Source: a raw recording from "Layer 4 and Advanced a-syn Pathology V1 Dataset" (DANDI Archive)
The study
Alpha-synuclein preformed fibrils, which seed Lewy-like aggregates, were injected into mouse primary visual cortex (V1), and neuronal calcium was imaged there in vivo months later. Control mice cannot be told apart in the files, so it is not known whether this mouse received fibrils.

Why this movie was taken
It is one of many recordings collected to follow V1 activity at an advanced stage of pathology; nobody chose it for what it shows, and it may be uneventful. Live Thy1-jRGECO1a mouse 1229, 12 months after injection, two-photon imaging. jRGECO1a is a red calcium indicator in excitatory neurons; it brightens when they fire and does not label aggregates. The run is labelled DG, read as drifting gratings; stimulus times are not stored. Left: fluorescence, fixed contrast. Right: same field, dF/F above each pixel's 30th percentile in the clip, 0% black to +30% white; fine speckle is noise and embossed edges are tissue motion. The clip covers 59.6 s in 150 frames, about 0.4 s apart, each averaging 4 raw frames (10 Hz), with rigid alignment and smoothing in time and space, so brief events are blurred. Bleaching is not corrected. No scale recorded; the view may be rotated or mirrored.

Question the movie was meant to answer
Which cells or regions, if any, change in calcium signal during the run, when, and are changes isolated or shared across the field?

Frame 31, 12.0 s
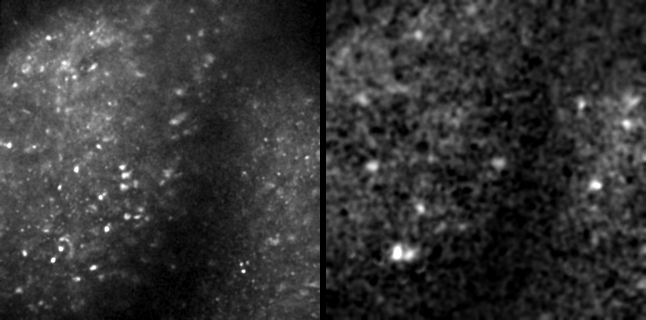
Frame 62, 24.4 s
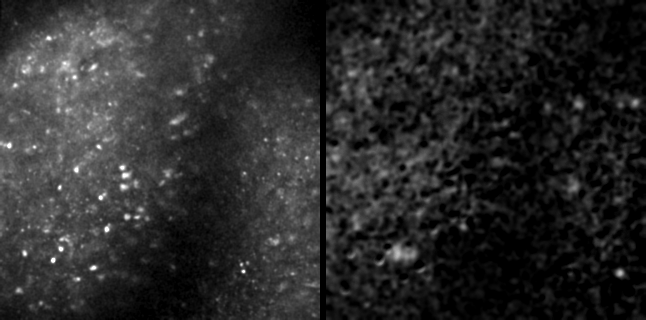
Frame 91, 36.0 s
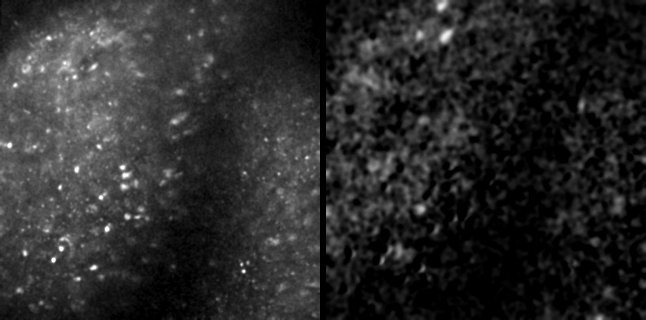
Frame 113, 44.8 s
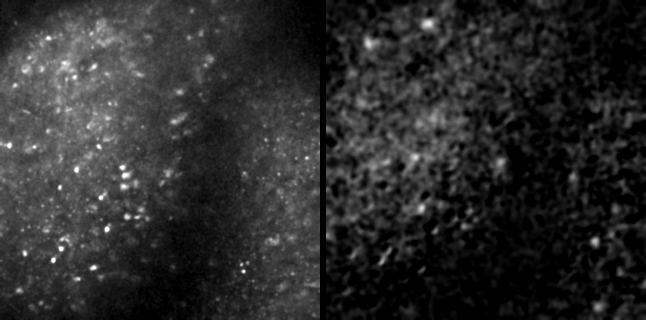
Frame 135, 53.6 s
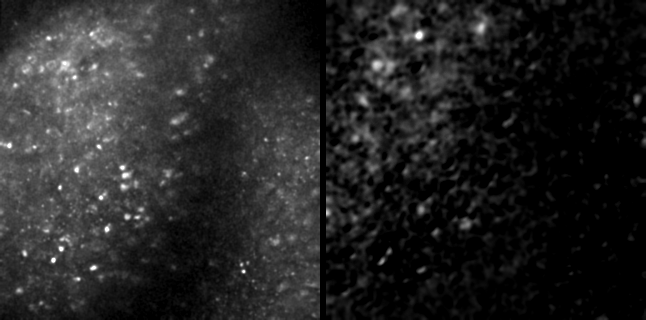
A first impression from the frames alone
The ring-shaped soma seems to return more often than noted, late in the 4 s cycle and at intervals that repeat. Seen: after 6.0, 18.0 and 38.0 s, the same site is almost the only thing above baseline in the dark field at 50.8 s, and a close pair is lit there at 57.6 s. The three strong events all fall about 2.0 s into a cycle counted in 4.0 s steps, shortly before the field-wide lows. The separations 6 to 18 and 38 to roughly 50 s are about 12 s, 6 to 38 is 32 s, and 6 to about 50 is 44 s. These are the three lags at which the field's activity patterns were reported to resemble each other. Inference: this could be a tuned neuron meeting the same grating again in a fixed stimulus order. The faint 50.8 s signal may be the tail of an event just before it, and 57.6 s does not fit the lags. Few events and lags chosen after the fact leave chance open.

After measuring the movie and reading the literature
One cell's flashes repeat every 32 seconds
One nerve cell in a mouse's visual cortex lights up about six times in a minute, and its pattern of strong and weak flashes comes back once after 32 seconds, as would be expected if it prefers certain moving stripes shown in a repeating order of eight, although the stripe times themselves are not recorded.

The test that would settle this, event times against the stimulus list, cannot be run: no stimulus times are stored. The cell could not be found in the other runs of this mouse. What follows is one cell, two passes.

A ring-shaped nerve cell in this V1 field returns more often than first noted. After neuropil subtraction it brightens at 6.0, 18.0, 38.0, 50.4 and 58.0 s, and marginally near 26 s, which the reader missed. With motion regressed out the five clear events are 75, 18, 38, 14 and 16%, and the marginal one 10%, against a largest quiet excursion of 8.5%. The strongest two clip in the display, so their sizes are lower bounds.

The events are not a mix of 12, 32 and 44 s. In the 4 s beat they occupy slots 1, 4 and 6, then 9, 12 and 14: three of three pairs 32 s apart. The 58 s event, said not to fit, pairs with 26 s. The slot profile of the first pass predicts the second with r = 0.957 (exact permutation p = 0.0044); whole 4 s blocks give 0.92, p = 0.007. Without the strongest pair the evidence is marginal (p 0.03-0.054). The companion does not share the profile (r = -0.28).

If the stimulus order is fixed, the rest of the field should also recur at 32 s. With the cell masked, patterns 32 s apart are more alike than those 24, 28, 36 or 40 s apart in four of five grating runs from three mice (1166 is the weakest, p 0.006-0.066), and not in the one spontaneous run or in this mouse's 13-month run. The effect is small. ROI-level tests did not reach significance outside the main movie.

Averaging four raw frames and smoothing over neighbouring frames blur about 1 s and cannot create a 32 s repeat. The 60 s excerpt limits the test to under two cycles. The baseline is fixed per pixel and the traces come from the fluorescence panel.

The best explanation is an ordinary tuned neuron seeing eight 4 s stimuli in a repeating order. The recurrence is seen; that the slots are grating directions is inferred. Chance, motion, light leak and an intrinsic rhythm are less likely but not all excluded.

No source paper was found. The nearest opened paper, PMC6181368, already shows V1 cells of this mouse line tuned to eight grating directions. What is left is technical: an inferred 32 s stimulus cycle in four of the five grating runs opened. Nothing here concerns pathology.

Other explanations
1. Chance alignment of few events, helped by selection (about 0.06). For: the reader picked this soma for its repeats; two passes; p 0.03-0.054 without the strongest pair. Against: full profile p 0.004-0.008 in four windows; 32 s also recurs with the cell masked.
2. Motion or focus artefact locked to the beat (about 0.02). For: embossed edges, 0.5 px shifts. Against: profile unchanged after motion regression; both soma halves agree (r 0.96, 0.99); 0 of 188 positions in the same territory reach r 0.95, though most of these are not cells. Focus was not measured directly.
3. Stimulus-locked arousal or monitor light (about 0.02 for the soma). For: 4 s modulation even in dark corners, 1.6-2.5%. Against: removed by local subtraction, and it cannot pick three slots in one cell.
4. Intrinsic slow rhythm (about 0.03). For: no stimulus times. Against: the same 32 s in three mice and not in the spontaneous run, but that is one run of one mouse, so this is weakly excluded.
5. Disease-related hyperactivity: untestable, since injection status is unknown; nothing here requires it.

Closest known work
Nearest: PMC6181368 (opened, passages and a long section): Thy1-jRGECO1a mice, two-photon V1, gratings in 8 directions, tuned single cells over 5 trials (text and Fig 3b caption; figure not seen). Same: indicator line, area, selective repeated responses. Differs: anaesthetised, known stimulus times, no fibrils. Left as new: only the inferred 32 s stimulus cycle of this dataset, a technical point and not biology.
PMC6448874 (opened in passages): V1 neurons tuned to 8 directions over 5 repeats; differs in 3 s + 5 s timing and random order.
PMC8643497 (opened in passages): fibril-injected mice, calcium imaging in somatosensory cortex at 9 months, raised activity and synchrony; differs in area and has no grating repeat.
PMC7092962 (not opened, abstract only): about half of mouse V1 neurons reported to respond to gratings.

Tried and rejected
Pattern similarity by lag is inflated at every multiple of 4 s, so the 4 s phase mean was removed and blocks permuted. That null still included short lags depressed by detrending, so it was replaced by a lag-matched test, on which the field claim now rests; 32 s is not always the top lag (20 or 44 s equals or exceeds it in some detrendings of the main and 1166 movies). In a check, 12 s exceeded or matched 32 s in the main, 1166, 13-month and spontaneous movies, so 12 s similarity is not evidence. ROI versions: a check gave 32 s only in the main movie (p 0.010; other grating runs 0.28, 0.37, 0.50 and 1.0), and the share of ROIs with best lag near 32 s was near chance (0.12 against 0.098); a check gave mean r 0.16 +/- 0.09 in main, 0.08 +/- 0.06, 0.00 +/- 0.04 and 0.26 +/- 0.12 in the other three 12-month runs: not decisive. About 15% of 33 active ROIs in the main movie exceeded r 0.8 at 32 s, but 15% also did at 44 s. The companion does not repeat at 32 s. Matching fields between 1229 runs failed. One script crashed, redone in a check. The reader's count of pairs at 12, 32 and 44 s gives p 0.0037, and the six-event count p 0.007; both post hoc and not relied on.

